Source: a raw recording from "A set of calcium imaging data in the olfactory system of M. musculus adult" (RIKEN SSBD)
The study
In vivo two-photon GCaMP imaging at several levels of the adult mouse olfactory system, comparing activity during nasal airflow and during odors at several dilutions.

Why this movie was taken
It is one trial of a concentration series with acetophenone and guaiacol; here acetophenone 1:300 (read from the file label). The mouse is tracheotomized, with artificial sniffing, one cycle per 0.6 s (inferred). GCaMP3 is in mitral/tufted cells of the olfactory bulb, probably dendrites in glomeruli (inferred); no structure is labelled. Both panels show the same 509 x 24 µm strip, 0.66 µm per pixel after 3x enlargement. Top: fluorescence in gray. Bottom: dF/F against the mean of 48-53 s, blurred by 4 µm: black no change, red +30%, yellow +80%, white +150% or more, blue -25%, cyan -50%. The 207 frames, 0.106 s apart, each average 3 scans and cover 48.0-69.8 s of a 73 s recording. Odor onset is not recorded; about 55 s is inferred from other trials in the series. Odor offset and sniff phase are unknown. Motion and bleaching are not corrected and detector offset is not subtracted, so tissue shifts can mimic signal changes.

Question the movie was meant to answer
Does fluorescence in this strip change around the odor period, and if so where, when and in which direction?

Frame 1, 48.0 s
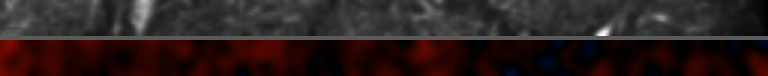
Mitral and tufted cells are the output neurons of the olfactory bulb. Each sends a primary dendrite into a glomerulus, where its tuft receives glutamate from sensory axons that share one odorant receptor, while periglomerular and short-axon cells restrain that input. Spikes and synaptic drive let calcium into the dendrites, and GCaMP3 reports it as brighter fluorescence, with a short lag. Because sensory neurons also respond to airflow [PMC7378796], artificial sniffing alone can pace these cells; the trial asks what acetophenone adds to, or subtracts from, that activity.

The strip probably crosses the tufts of several neighbouring glomeruli: the resting GCaMP3 signal forms a fine, felted neuropil divided by darker gaps, with a few brighter profiles that may be thick dendrites or cell bodies.

The cells are now in their pre-odor state, some 7 s before the inferred onset. Much of the neuropil sits slightly above its own 48-53 s mean, by roughly 5-10%, more consistently in one half of the strip, while a few small patches in the other half lie just below it. Such a weak, widespread elevation could be one phase of sniff-driven calcium, but slow bleaching or a small tissue shift would look similar, and one frame cannot separate them.

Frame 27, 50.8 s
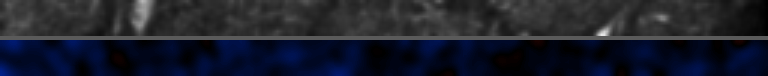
The mitral/tufted dendrites are still in their pre-odor state, and their calcium follows the artificial sniff. Across much of the strip the GCaMP3 signal crests near 48.6, 49.3, 49.8 and 50.4 s and sinks in between, about one cycle per 0.6 s, and is now in a trough. The swings are small, roughly 10% from trough to crest, and each returns to the same level, so bleaching cannot explain the early elevation.

Glomeruli couple to the rhythm unequally. The half away from the darker end and the dark end swing most, the neuropil around the forked central process about half as much, and the neuropil just beyond it, toward the darker end, hardly at all. The dark end also lags the others by nearly 0.1 s, so its signal can still be high while the opposite half is turning down.

Such differences in strength and phase fit glomerulus-specific airflow input. The processes move by less than about 0.2 µm with the rhythm, so sideways pulsation contributes little, although depth changes could add to it. An odor response must outlast or exceed these swings.

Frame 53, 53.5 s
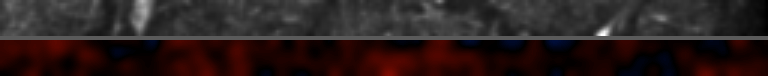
The mitral and tufted cells are still at rest before the odor, and sniffing keeps pacing their calcium around the same level. The dendritic GCaMP3 signal crests about every 0.6 s, near 51.0, 51.6, 52.2, 52.8 and 53.4 s, and falls below its mean between these crests. The present moment lies just after a crest, with the core neuropil around the forked central process and most of the half away from the darker end about 5% above the mean.

The crests do not grow and the troughs do not deepen, and the swings stay near 10% from trough to crest, so the present rise is not an odor response. The dark end is again slightly late and reaches its crests after the other regions. The neuropil between the forked process and the oblique process stays almost flat, which suggests that its sensory input responds little to airflow alone.

The bright processes keep their positions, so large lateral movement is unlikely; small depth shifts with pulsation could still contribute.

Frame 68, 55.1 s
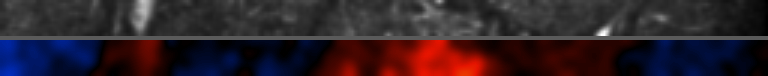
The mitral and tufted dendrites around the forked central process now break away from their neighbours, probably as the odor response begins. Through 54.8 s they stayed within about 10% of rest, but by 55.1 s their GCaMP3 signal is roughly 20-30% above it. The forked process keeps its outline, so a tissue shift is an unlikely cause. Such a local rise fits one or a few glomeruli whose receptors bind acetophenone, near the inferred onset, though a single moment cannot yet show that it lasts. At the same time the thick bright profile in the opposite half gains about 10%, a possible second site.

Before this, the sniff rhythm continued unchanged, high at 53.5, 54.0 and 54.6 s and low at 53.7, 54.3 and 55.0 s; around the forked process the 54.0 s crest was only slightly larger than usual, about 10%.

The neuropil toward both ends is now in or just past a sniff trough: the dark end lies about 5% below rest and the far end about 10%. These dips are close to earlier troughs, so they are not yet evidence of odor-evoked inhibition.

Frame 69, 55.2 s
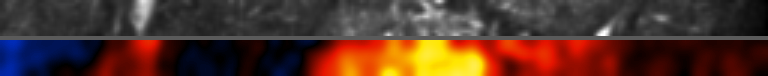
The mitral/tufted dendrites around the forked central process are now strongly activated: within 0.1 s their GCaMP3 signal climbs from roughly 30% to 80% or more above rest. That is several times the earlier sniff-paced swings, and the neuropil brightens in place with its fine processes keeping their positions, so this is very probably the odor response. The active domain spans about 120 µm, enough for one large or two adjoining mouse glomeruli, and ends sharply against nearly unchanged neuropil on the side away from the darker end. Such an edge fits receptor-specific input. So steep a rise suggests near-synchronous sensory input driving bursts in sister cells.

Toward the darker end, the adjoining neuropil follows more weakly, to about 30%, through lesser drive, a sniff-phase upswing or stray light from its neighbour. The dip beyond it has already reversed, favouring a sniff trough over inhibition there; the opposite end remains about 10-20% low, still unresolved.

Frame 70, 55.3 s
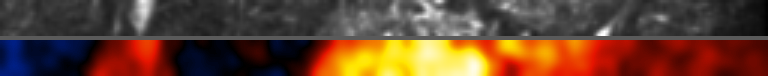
The acetophenone-responsive mitral/tufted dendrites are still being driven. In one further 0.1 s step their GCaMP3 signal goes from about 80% to well above 100% over rest in the brightest part. The domain grows in strength more than in width: its edge away from the darker end stays put, as expected if input is confined to particular glomeruli. Calcium is probably still entering during the burst, with GCaMP3's slow rise lagging behind it.

The neuropil toward the darker end now climbs to about 30-65%, in patches separated from the core by a narrow weaker seam. That favours a second glomerulus over stray light alone. Beyond it, the dark end reaches about 15%, roughly twice its largest pre-odor crest, so it may be receiving a first, weak dose of odor-driven input on the same sniff.

In the opposite half, a patch beside the thick bright profile strengthens to about 20-35%. Having begun to rise together with the core, it is probably a weaker response rather than a sniff swing. The flanking neuropil, which should be at a sniff crest now, stays at rest, and the far end remains slightly low. Missing crests could mark inhibition, but one cycle cannot prove it.

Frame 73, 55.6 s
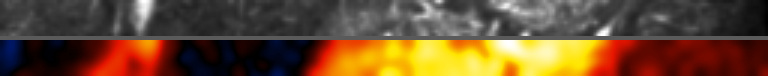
The mitral/tufted dendrites of a second, adjoining domain now join the response at strength, about 0.3 s after the first. Toward the darker end, their GCaMP3 signal climbs steadily from about 45% to 100% above rest, and more in the brightest part, with no sign yet of levelling. The domain spans about 75 µm, a typical glomerular width, and stops near the thin oblique process. The core meanwhile passes its peak and eases by some 10-20%, most clearly beside the forked process. Stray light would have followed the core, so this separate time course supports a second glomerulus. Its sensory neurons may bind acetophenone less tightly or receive it later, or local inhibition may delay its cells.

The patch beside the thick bright profile also keeps rising, to about 35-60%, so it is very probably a third, weaker response that began with the core. The far end beyond it mostly returns to near rest, which leaves inhibition there unsettled. The dark end has slipped back to about 10-15%, as expected after a first weak sniff response.

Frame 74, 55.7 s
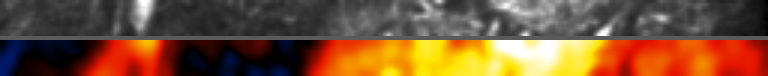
The mitral/tufted dendrites toward the darker end are now recruited strongly, about half a second after the core. In a single 0.1 s step their GCaMP3 signal rises from about 10-15% to 30-55% above rest across roughly 90-100 µm. Stray light is unlikely to explain the step, since the second domain was already strong while this end stayed low, and a weaker seam beside the oblique process still separates them. The step comes one sniff cycle after the core's onset and follows a small rise on the first odor sniff. These cells therefore probably need repeated odor-laden sniffs to build up, through weaker receptor binding, slower odor arrival or early local inhibition. A brief upswing or tissue shift remains possible until it lasts.

The second domain keeps climbing, to about 120%, and 150% in its brightest part, while the core continues to ease, to about 55-75%. The third patch holds at about 35-55%, which strengthens it as a real response. The far end stays within a few percent of rest, lowest at its very end, so inhibition remains unproven.

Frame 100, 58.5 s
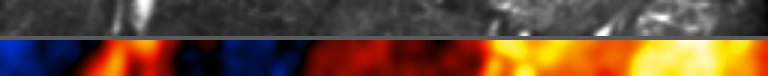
The mitral/tufted domains now part ways: the core's response was transient, while its neighbours keep responding, in pulses locked to the sniff. Core dendritic GCaMP3 falls from about 55-75% above rest to about 40-50% by 56.1 s and 25-30% by 56.8 s, then slowly to 10-20%. Firing probably fell sharply after the first sniffs, through local inhibition, depolarization block or adapting input. Odor offset is unlikely, because the dark-end domain climbs sniff by sniff, from about 75% at 55.9 s to 115% at 56.5 s and 130% at 57.1 s, then crests near 135-140% with troughs near 100%. This roughly 55-60 µm domain is therefore a real, progressively recruited response. The second domain pulses too, but its crests shrink each cycle, from about 125% at 56.4 s to 90-100% by 58.2 s, as expected from adapting input or growing inhibition.

The third patch holds at about 40-65% along the bright profiles, so it too is sustained.

The far end settles about 5-10% below rest, 15-20% at its outermost part, and its sniff crests almost vanish while the neuropil between the third patch and the core keeps a reduced rhythm. Loss of both level and rhythm makes odor-evoked inhibition probable there.

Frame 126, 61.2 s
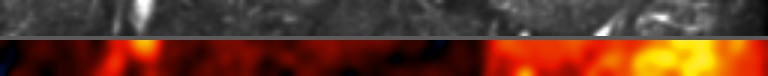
The far-end mitral/tufted dendrites are now released from suppression just as the strongest responder loses drive, probably because the odor has ended. Far-end GCaMP3 stayed about 7-10% below rest, 15-20% at its outermost part, with almost no sniff rhythm from 58.5 to 60.8 s, then rose to about 5% above rest by 61.2 s. So flat a dip with so abrupt a recovery argues against bleaching or slow drift and strengthens odor-evoked inhibition, probably through periglomerular or short-axon cells, which inhibit all classes of bulb output neuron [PMC6565375]; reduced sensory input or a sudden focal shift remains possible.

The dark-end domain had kept pulsing once per sniff, cresting at about 130-135% through 60.7 s. The next crest fails: the signal drops to about 70% and only pauses at 75% at 61.2 s. About ten odor-driven pulses fit an odor lasting roughly 6 s.

The second domain's pulses have shrunk throughout, from crests near 75-80% to about 50% by 60.6 s and 35% now, so its decline began well before offset and probably reflects adaptation or growing inhibition. The third patch persists at about 30-55%, and the core stays only slightly raised.

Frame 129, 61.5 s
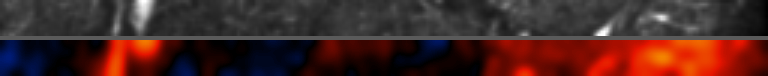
The acetophenone-driven mitral/tufted domains keep losing calcium together, as expected if excitatory drive has largely stopped, probably after odor offset. Within 0.3 s dendritic GCaMP3 in the second domain roughly halves, from about 35% to 15% above rest, and the dark-end domain falls from about 75% to 40%. This resembles the steep falls between its earlier odor pulses, but no new pulse interrupts it, so little new calcium need be entering.

Some of the fall is probably a sniff trough, because the far-end neuropil slips from about 5% above to a few percent below rest and the neuropil between the third patch and the core from about 10% to just below rest. The core changes less and is now nearly at rest. The far end's return was therefore partly a sniff upswing, although its present dip is shallower than the earlier suppression, so release from inhibition remains plausible.

In the third patch, the thick bright profile eases from about 55% to 40%, while the thin process beside it rises slightly, to about 35-40%. They may belong to different cells, with the thin one still driven or clearing calcium more slowly.

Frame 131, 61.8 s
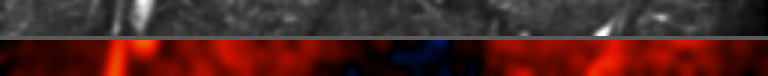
The mitral/tufted dendrites outside the main responders are probably back under sniff-paced drive. Dendritic GCaMP3 in the neuropil between the third patch and the core climbs from about rest to 15-20% above it, mostly in the last 0.1 s, and the far end rises to about 6%. This upswing follows the previous one by about 0.6 s, one sniff cycle, which supports reading the 61.5 s dip as a trough. In the former neuropil the peak is about twice the largest pre-odor crest, so rebound from inhibition may add to it, but one cycle cannot show that.

The core does not join in: its dendrites stay near rest, and a few percent below it around the forked process. Lingering local inhibition or adapted sensory input could keep them quiet after their transient burst.

The dark-end domain still loses calcium, from about 40% to 15-20%, while the second domain levels off near 15%, perhaps because the same upswing offsets its decay. The third patch holds at about 30-40%, outlasting the other responders.

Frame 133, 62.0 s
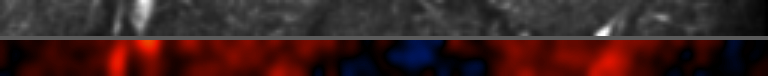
The mitral/tufted dendrites are probably entering the next sniff trough, and in the dark-end domain the calcium left by the odor is nearly gone. Over 0.2 s its dendritic GCaMP3 falls from about 15-20% above baseline to about 4%, with a few spots just below. The neuropil between the third patch and the core sinks from about 17% to 11%, and the far end eases more weakly, approaching the trough expected one cycle after 61.5 s. This shared fall supports sniff pacing, with calcium clearance adding to the dark end's drop.

The second domain keeps about 12%, so it now outlasts the dark-end domain despite fading earlier. The oblique process at their border stays near 25%, and the third patch's processes ease to about 25-30%. Thick dendrites probably clear calcium more slowly than fine tufts, although lingering drive or a slight shift of these bright structures could contribute.

Around the forked process, the core lies about 4% below rest, with spots near 9%. This fits a post-response undershoot deepened by the trough, but does not prove inhibition.

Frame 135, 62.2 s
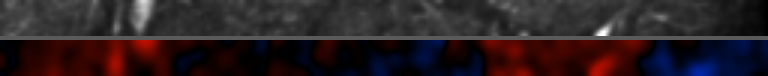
The mitral/tufted dendrites of the dark-end domain now overshoot their return to rest. Within 0.2 s their GCaMP3 signal passes from about 4% above to 4-5% below baseline, and to 10-15% below in spots, so the domain has not settled at its pre-odor level. Because clearance of odor-evoked calcium alone would stop at baseline, reduced firing probably adds to the fall, through after-inhibition, adapted sensory input or a sniff trough. Pre-odor troughs were as deep, so a lasting undershoot is not yet shown.

The trough spreads unevenly. The far-end neuropil dips to about rest at 62.1 s, about 0.6 s after its last low, and is back to about 5% above by 62.2 s, while the neuropil between the third patch and the core is still falling to rest. In this cycle the glomeruli are therefore out of step, which favours local sniff-paced activity over one strip-wide tissue shift.

The second domain decays slowly to about 8% and the third patch to about 15%; the core stays slightly low.

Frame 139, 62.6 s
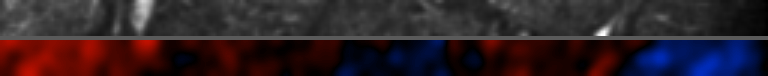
The far-end mitral/tufted dendrites, suppressed during the odor, now respond to a sniff much more strongly than before it. Their GCaMP3 signal jumps from about 5% to 20% above rest within 0.1 s, peaks near 27% at 62.4 s, and eases to about 15% by 62.6 s. This peak comes about one sniff cycle after the 61.8 s upswing and is some four times the pre-odor crests, so rebound after inhibition is plausible, though stronger airflow drive could also do it. The neuropil between the third patch and the core follows about 0.1 s later and more weakly, to about 10%, then falls, consistent with glomerulus-specific timing.

The dark-end domain shows no upswing: it sinks steadily from about 5% to 10% below rest. A sniff trough alone is therefore less likely there, and after-inhibition or adapted input more so. A tilt of the tissue could raise one end and dim the other, but the processes hold position. The core stays slightly low, while the second domain fades to about 5%.

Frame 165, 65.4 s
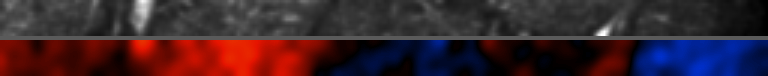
The mitral/tufted dendrites between the third patch and the core have taken over as the most strongly modulated group, probably through enhanced sniff-paced drive. Their GCaMP3 signal leaps from about rest to 23% above it by 63.0 s, then repeats every 0.6 s, cresting at about 25% and falling only to 6-11%. Both the swing, nearly twice its pre-odor size, and the level between sniffs are raised, and both stop at a fixed oblique border with the core. One glomerular domain may thus have gained sensitivity to airflow through rebound after the odor, or the airflow itself may be stronger after odor delivery. The far end swings in step between about 0-5% and 15%, so its 62.4 s peak was brief but its raised state was not.

The dark-end domain stays about 10-15% below rest, 20% in spots, in every frame and barely follows the sniff. This is a lasting undershoot. It reaches its floor within about 2 s of probable offset and then stays level, so after-inhibition or adapted input is likelier than bleaching or drift. The core stays slightly low, and the second domain is near rest, with only its oblique process up to 10% up.

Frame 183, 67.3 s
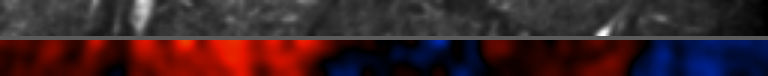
The mitral/tufted dendrites between the third patch and the core keep following the sniff cycle directly. Their GCaMP3 signal reaches about 23-26% above rest at 65.4, 66.0, 66.6 and 67.3 s and falls to about 6-8% in between, three successive cycles of roughly 0.6 s. The far end moves in step, but its crests shrink from about 15% to 8% and its troughs reach rest or slightly below, so its raised post-odor level is wearing off. Airflow-driven input is the likely pacemaker; ventilation-linked pulsation could share the rhythm, but the processes hold position to within a fraction of a micrometre and the swing stops at the same border with the core.

The middle domain's troughs still stay above rest, through incomplete clearance or lasting excitability.

The former responders barely join in. The core stays near or slightly below rest, the second domain swings only between about 1% and 5%, and the dark end remains 8-14% low through every cycle. This fits adapted input or lingering inhibition in those glomeruli.

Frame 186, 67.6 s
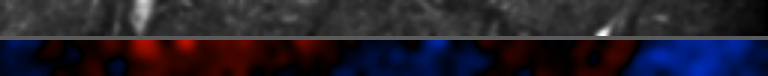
The mitral/tufted dendrites between the third patch and the core are now in the quiet part of the sniff cycle, losing the calcium they gained in the last upswing. Their GCaMP3 signal falls from about 23% to 15% above rest in the first 0.1 s, then more slowly to about 6%. A smooth, decelerating fall fits clearance after a burst, with little new firing. It is quicker than the dark-end domain's decline after the odor, so a smaller calcium load, inhibition between sniffs or some depth pulsation may add to it.

The far end sinks in step, from about 8% to 1-2% below rest, reaching its low at nearly the same time, which fits a shared sniff clock. The thick bright profile of the third patch eases too, from about 25% to 17%, so it retains more signal than the neuropil but still follows the cycle.

The core slips to about 3-5% below rest and the second domain to near rest. The dark end stays 10-15% low, so its undershoot continues.

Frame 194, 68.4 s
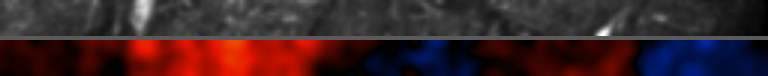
The mitral/tufted dendrites between the third patch and the core take two more sniff-paced calcium rises. Their GCaMP3 signal climbs from about 6% to 17% in one 0.1 s step, peaks near 25% at 67.8 s, falls back to about 7% by 68.1 s, then rebounds to about 26% by 68.4 s. Each rise probably reflects a volley of airflow-driven sensory input. The even 0.6 s spacing shows that this domain's enhanced drive persists, though ventilation-linked depth pulsation may still contribute.

The far-end dendrites swing in step, from about 6% above to 4% below rest, at roughly their pre-odor size and level; they cross rest sooner only because they oscillate around it, whereas the middle domain oscillates around a raised level. The third patch's thick profile also rises and falls, between about 18% and 30%, so slow clearance alone does not explain its signal.

The second domain gains only about 5%, the core stays near or slightly below rest, and the dark end remains about 8-11% low.

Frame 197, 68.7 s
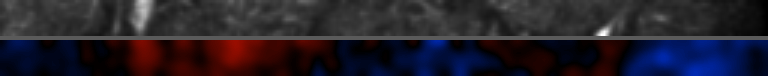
The mitral/tufted dendrites between the third patch and the core clear the calcium from their latest sniff-paced rise, with little sign of new input. Their GCaMP3 signal falls from about 26% above rest to 20% at 68.5 s, 12% at 68.6 s and roughly 8% by 68.7 s, about 0.6 s after the last trough. The successive troughs are similar, so this domain probably still cycles around a raised baseline rather than winding down.

The far-end dendrites fall together with them, from about 4% above to 3% below rest, and level off at the same point in the cycle. Both regions therefore appear to follow one sniff clock with nearly the same phase; what differs is how strongly and around which level each responds. The third patch's thick profile falls along with the fine neuropil, from about 30% to 13%, which further weakens a slow-clearance reading.

The second domain slips to near rest, and the core stays about 1-5% below it. The dark end stays about 10% low, so its undershoot persists through another cycle.

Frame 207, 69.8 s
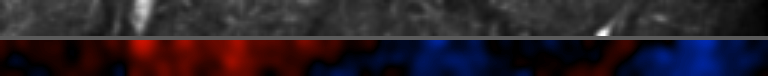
The mitral/tufted dendrites between the third patch and the core complete two more sniff-paced rises, so their enhanced rhythm outlasts the probable odor offset by more than 8 s. Their GCaMP3 signal reaches about 22% above rest at 69.0 and 69.6 s and drops to about 7% at 69.3 s and 10% by 69.8 s. The troughs stay above rest and the peaks are only slightly lower than before, so the enhancement is fading slowly, if at all. The far end swings between about 10% above and 5% below rest, in step with the middle domain and close to its pre-odor behaviour.

The three strong acetophenone responders take little part: the core stays slightly low, the second domain hovers near rest, and the dark end remains about 8-12% low. The odor period thus probably left opposite after-effects in different glomeruli: adapted input or lingering inhibition in responders, and greater sniff coupling in a neighbour that the odor did not visibly excite. A change in airflow after odor delivery could also raise that coupling, and a single trial cannot exclude some pulsation in the rhythm.

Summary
Mitral and tufted cells receive odor input through dendritic tufts in glomeruli, each fed by sensory axons sharing one receptor, while local interneurons restrain them. GCaMP3 reports their calcium. From 48 to 55 s the dendrites cycled once per 0.6 s, by about 10% from trough to crest where coupling was strongest, paced by sniffing. At 55.1-55.3 s a core domain rose to about 100% above rest, and a third patch beside the thick bright profile began a weaker, sustained response of 40-65%. A second domain passed 100% about 0.3 s later, and the dark-end domain built up sniff by sniff, from 55.7 s to above 100% by 56.5 s. The core faded within about 2 s and the second domain's pulses shrank steadily, while the dark end kept pulsing to about 135% until 60.7 s. The far end stayed about 5-10% below rest, nearly without sniff rhythm, from about 56 to 60.9 s. Around 61.1 s it recovered as the dark end's pulses stopped, probably at odor offset. Afterwards the dark end settled about 10-15% below rest, while the middle domain, between the third patch and the core, cycled every 0.6 s between about 7% and 25%, until 69.8 s.

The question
Yes: fluorescence changes around the inferred odor period, in both directions. Increases begin at 55.1-55.3 s in the core and third patch, spread to the second domain by 55.6 s and strongly to the dark end from 55.7 s. They far exceed the pre-odor swings, and the fine processes move by well under 1 µm, so tissue movement is an unlikely cause. Decreases are weaker: the far end during the odor, and the dark end, with the core slightly, afterwards. The far-end dip and the core's slight undershoot recur in the same places in the other four trials of this mouse. The dark-end undershoot is as deep or deeper after acetophenone 1:100 and shallower after 1:2700, which drift or bleaching would not predict. Percentages are probably lower bounds, since the detector offset is included. Odor timing is inferred and no blank trial was available, so attribution to acetophenone remains probable.

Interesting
1. Neighbouring domains respond with different time courses: the core early and brief, the dark end half a second later, stepwise and sustained. The dark end is equally late at acetophenone 1:100 and 1:2700 but responds on the first sniff to guaiacol, so the delay depends on the odor, not on a slow glomerulus. Receptor affinity, odor access or inhibition from the core could explain it. I am confident of the timing, not of its cause. Imaging sensory terminals and mitral/tufted dendrites together, with GABA receptors blocked, would separate these.

2. The middle domain is not visibly excited by the odor, and its sniff swing shrinks during it. Afterwards the swing nearly doubles and the troughs rise, for over 8 s. The same increase follows every odor and dilution in the set, so it is not specific to acetophenone; rebound from inhibition, or an airflow change when odor delivery ends, could cause it. Blank valve switches, a measured flow rate and a calcium-insensitive reference fluorophore would test it.

3. The far end loses both level and sniff rhythm during the odor, then overshoots to about 27% at 62.4 s, suggesting lateral inhibition and rebound. The dip is weaker with guaiacol. I am fairly confident of suppression, less of rebound. Sensory-terminal imaging and silencing of periglomerular or short-axon cells would distinguish inhibition from reduced input.

